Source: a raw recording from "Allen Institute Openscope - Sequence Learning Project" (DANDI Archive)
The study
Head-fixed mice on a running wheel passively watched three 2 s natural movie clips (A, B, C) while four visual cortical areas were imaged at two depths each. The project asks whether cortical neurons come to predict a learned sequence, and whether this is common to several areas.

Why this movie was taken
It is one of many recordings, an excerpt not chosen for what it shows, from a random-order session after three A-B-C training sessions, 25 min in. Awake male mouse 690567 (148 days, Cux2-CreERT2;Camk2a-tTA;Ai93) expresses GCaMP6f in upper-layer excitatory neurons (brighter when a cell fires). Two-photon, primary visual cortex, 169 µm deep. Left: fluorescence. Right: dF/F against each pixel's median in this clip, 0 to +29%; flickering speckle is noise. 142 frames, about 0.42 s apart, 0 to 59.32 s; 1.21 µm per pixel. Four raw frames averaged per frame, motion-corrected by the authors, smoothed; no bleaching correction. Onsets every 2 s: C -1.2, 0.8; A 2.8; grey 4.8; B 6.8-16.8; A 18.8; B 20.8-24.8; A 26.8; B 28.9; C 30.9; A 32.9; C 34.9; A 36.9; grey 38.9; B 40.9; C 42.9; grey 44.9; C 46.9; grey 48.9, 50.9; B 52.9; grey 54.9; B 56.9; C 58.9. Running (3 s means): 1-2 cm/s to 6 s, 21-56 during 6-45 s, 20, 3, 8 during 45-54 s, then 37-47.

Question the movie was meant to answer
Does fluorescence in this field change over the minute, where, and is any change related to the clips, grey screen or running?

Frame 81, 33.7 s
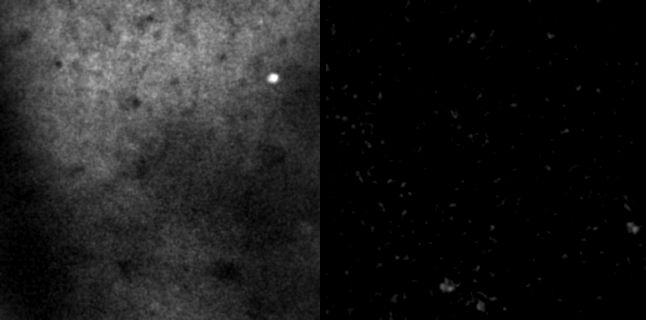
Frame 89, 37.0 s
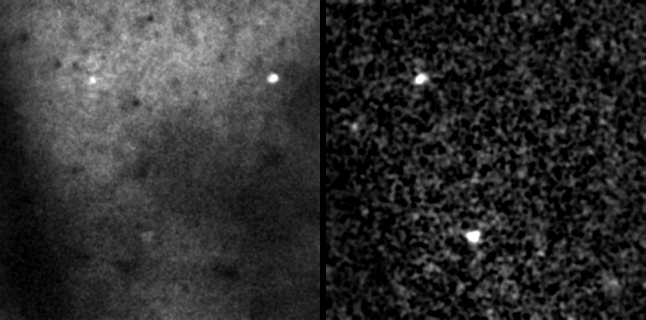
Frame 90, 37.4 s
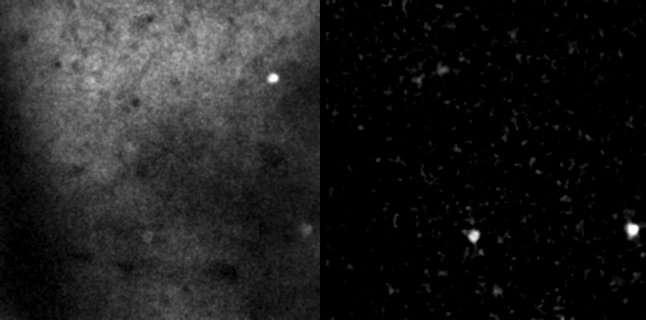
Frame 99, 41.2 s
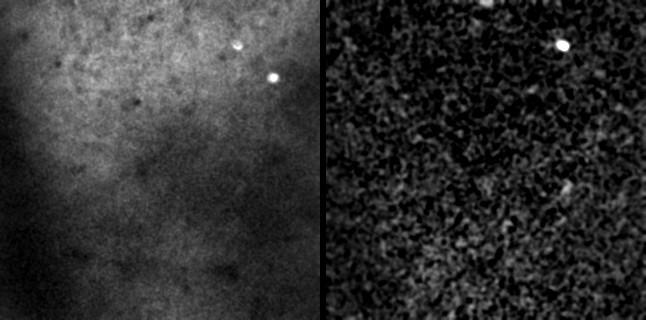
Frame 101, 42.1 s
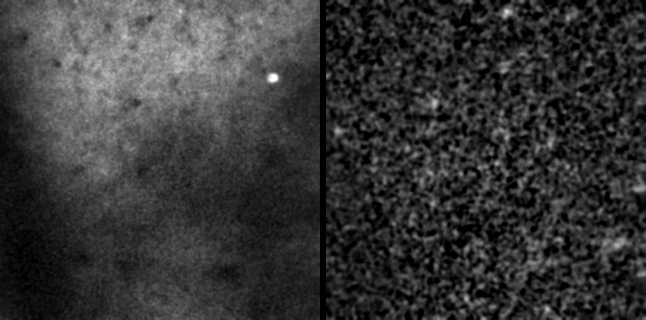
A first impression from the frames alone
A point on the bright neuron's dendrite may respond early in clip C while its soma stays silent. Seen: a compact site lights about 0.2-0.4 s into C in four showings (31.1, 35.3, 43.3 and 59.3 s). At 35.3 and 59.3 s it falls on the same spot, and the dendrite revealed at 50.1-50.5 s runs through that spot. The soma shows no dF/F excess at those moments. Established: pyramidal dendrites can produce local calcium signals without somatic spikes. Inference: this indicator-rich cell, which looks quiet until 50 s, may receive C-locked dendritic input that usually fails to fire it. A different neuron's process crossing the dendrite is an equally plausible reading.

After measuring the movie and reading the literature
A film-locked speck beside a quiet neuron's branch
In one minute of recording, a speck beside a branch of a bright mouse visual-cortex neuron lit up early in film clip C in 4 of 6 testable showings while the neuron's body stayed quiet, but the recording cannot decide whether the speck belongs to that neuron or to another cell's process touching it.

Two decisive tests are missing: a z-stack, and the many C showings outside this minute. What follows concerns one speck, one neuron, one minute.

Seen: a speck beside an upper branch of a very bright V1 neuron lights in 4 of 6 observable showings of clip C, peaking on one pixel each time, 0.23-0.44 s after onset, at 6.5-7.7 noise units. In 24 windows without C it crosses 5 units only during the neuron's own burst. An unsaturated ring around the soma is flat in these frames but rises in the burst, and neighbouring branch segments are silent. Field motion was at most 0.2 pixel. The first reader's observation is right. Two showings lack the response, with the mouse still or slowing; a role for running is untested.

Against a lasting C preference: the same neuron was recorded eight days earlier. A speck lies at the registered place and twice lights with a quiet soma, both times in B. Only 1 of about 8 C showings there has a clear early response, with the soma active.

Whose structure is it? Two findings favour another cell's process: the speck is round without spread along the branch, and it sits to the same side of the ridge in both sessions, by about 1-2 µm. Two favour the bright neuron: its branch is brightest at these rows during bursts in both sessions, and a randomly moved dendrite outline meets a repeatedly active site in only 10-16% of positions, although it meets some active site in 32-79%. Width does not help, because single events and the dendrite overlap in size. Optical section thickness can place two structures in one pixel. I lean slightly to another neuron's process (about 50%) over local calcium in this dendrite (about 38%). The reader called the two equally plausible, and the data barely improve on that.

Small sites locked to one moment of a clip are not rare: they occur elsewhere in this field and in 3 of 5 other movies. V1 layer 2/3 neurons are known to answer natural movies in brief, well-timed episodes (PMC8397750). The nearest dendrite study opened reports single-spine activity and warns that crossing axons and boutons imitate independent dendritic signals (PMC6821494). What is left as new is one V1 site tied to a clip moment, with its owner unknown. The record reports nothing on it, and I found no paper from the dataset. Cause, mechanism and any effect of training are untested.

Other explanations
1. Local calcium in a spine group, branch point or short segment of the bright neuron (reader's reading), about 38%. For: (a)-(c) above; within spine reach of the ridge; same place after 8 days with quiet soma. Spines can show calcium without shaft or soma signal (review PMC6664352). Against: off-axis in both sessions, no spread along the branch, and only 1 site on this arbor.
2. Small soma cap or axon bouton cluster, about 10%: field somata measure about 8-12 µm, larger than the speck; boutons cannot be resolved here.
3. Noise or motion, under 2%: z 6.5-7.7 at one pixel four times, shifts 0.2 px or less.
Separate question, is C locking real beyond this minute? Perhaps 65%. For: 4 of 6, and nothing in 24 other windows except the burst. Against: 2 of 6 missed, P post hoc, not repeated 8 days earlier. Running-dependent gain could explain the misses but is untested.

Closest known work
NEAREST OPENED: PMC6821494 (passages): dendrites of L2/3 and L5 motor-cortex neurons with soma or trunk as reference. Same: most dendritic transients coincide with global events, some activity is restricted to single spines, and crossing axons and boutons must be excluded because they look like independent dendritic activity. Differs: motor cortex, task, reconstructed dendrites. Left as new: one site in V1 repeating at a fixed moment of a film clip, ownership unknown.
PMC8397750 (passages): V1 L2/3 neurons answer repeated natural movies in sparse, well-timed episodes of unstable gain. Same: brief clip-locked events that vary between sessions. Differs: neurons as units, GCaMP6s, no dendritic site.
PMC6664352 (passages): review, spine calcium can be local. Principle only.
PMC6974354 (abstract only): V1 L5 apical dendrites strongly coupled to soma.
PMC10860604, PMC10192216 (abstracts only): OpenScope somata and distal apical dendrites across days.
PMC5030095 (abstract only): V1 pyramidal visual responses increase in locomotion.

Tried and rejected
Motion: shifts 0.2 px or less. Saturation hiding the soma: an unsaturated ring detects the burst and is flat in the events. Field-wide flicker: removed by local surround. 'Wider than the dendrite' as an argument for another cell: dropped, single events and dendrite widths overlap. 'Overlap is easily chance' as a strong argument: weakened, 10-16% for repeated sites. Soma below at 265 µm: none of five positions had early-C events, weak test. B locking in the earlier session: 1 clear hit of 8 B showings at +1.0-1.8 s, others at most 3.1.
EXCERPTING AND AVERAGING: four-frame averaging and smoothing cannot create repeats at one pixel, but blur latency to 0.42 s and widen the speck; optical section thickness can superpose two structures in one pixel, so the averaging could produce the apparent placement on the dendrite. A one-minute excerpt with six testable C showings could overstate locking.

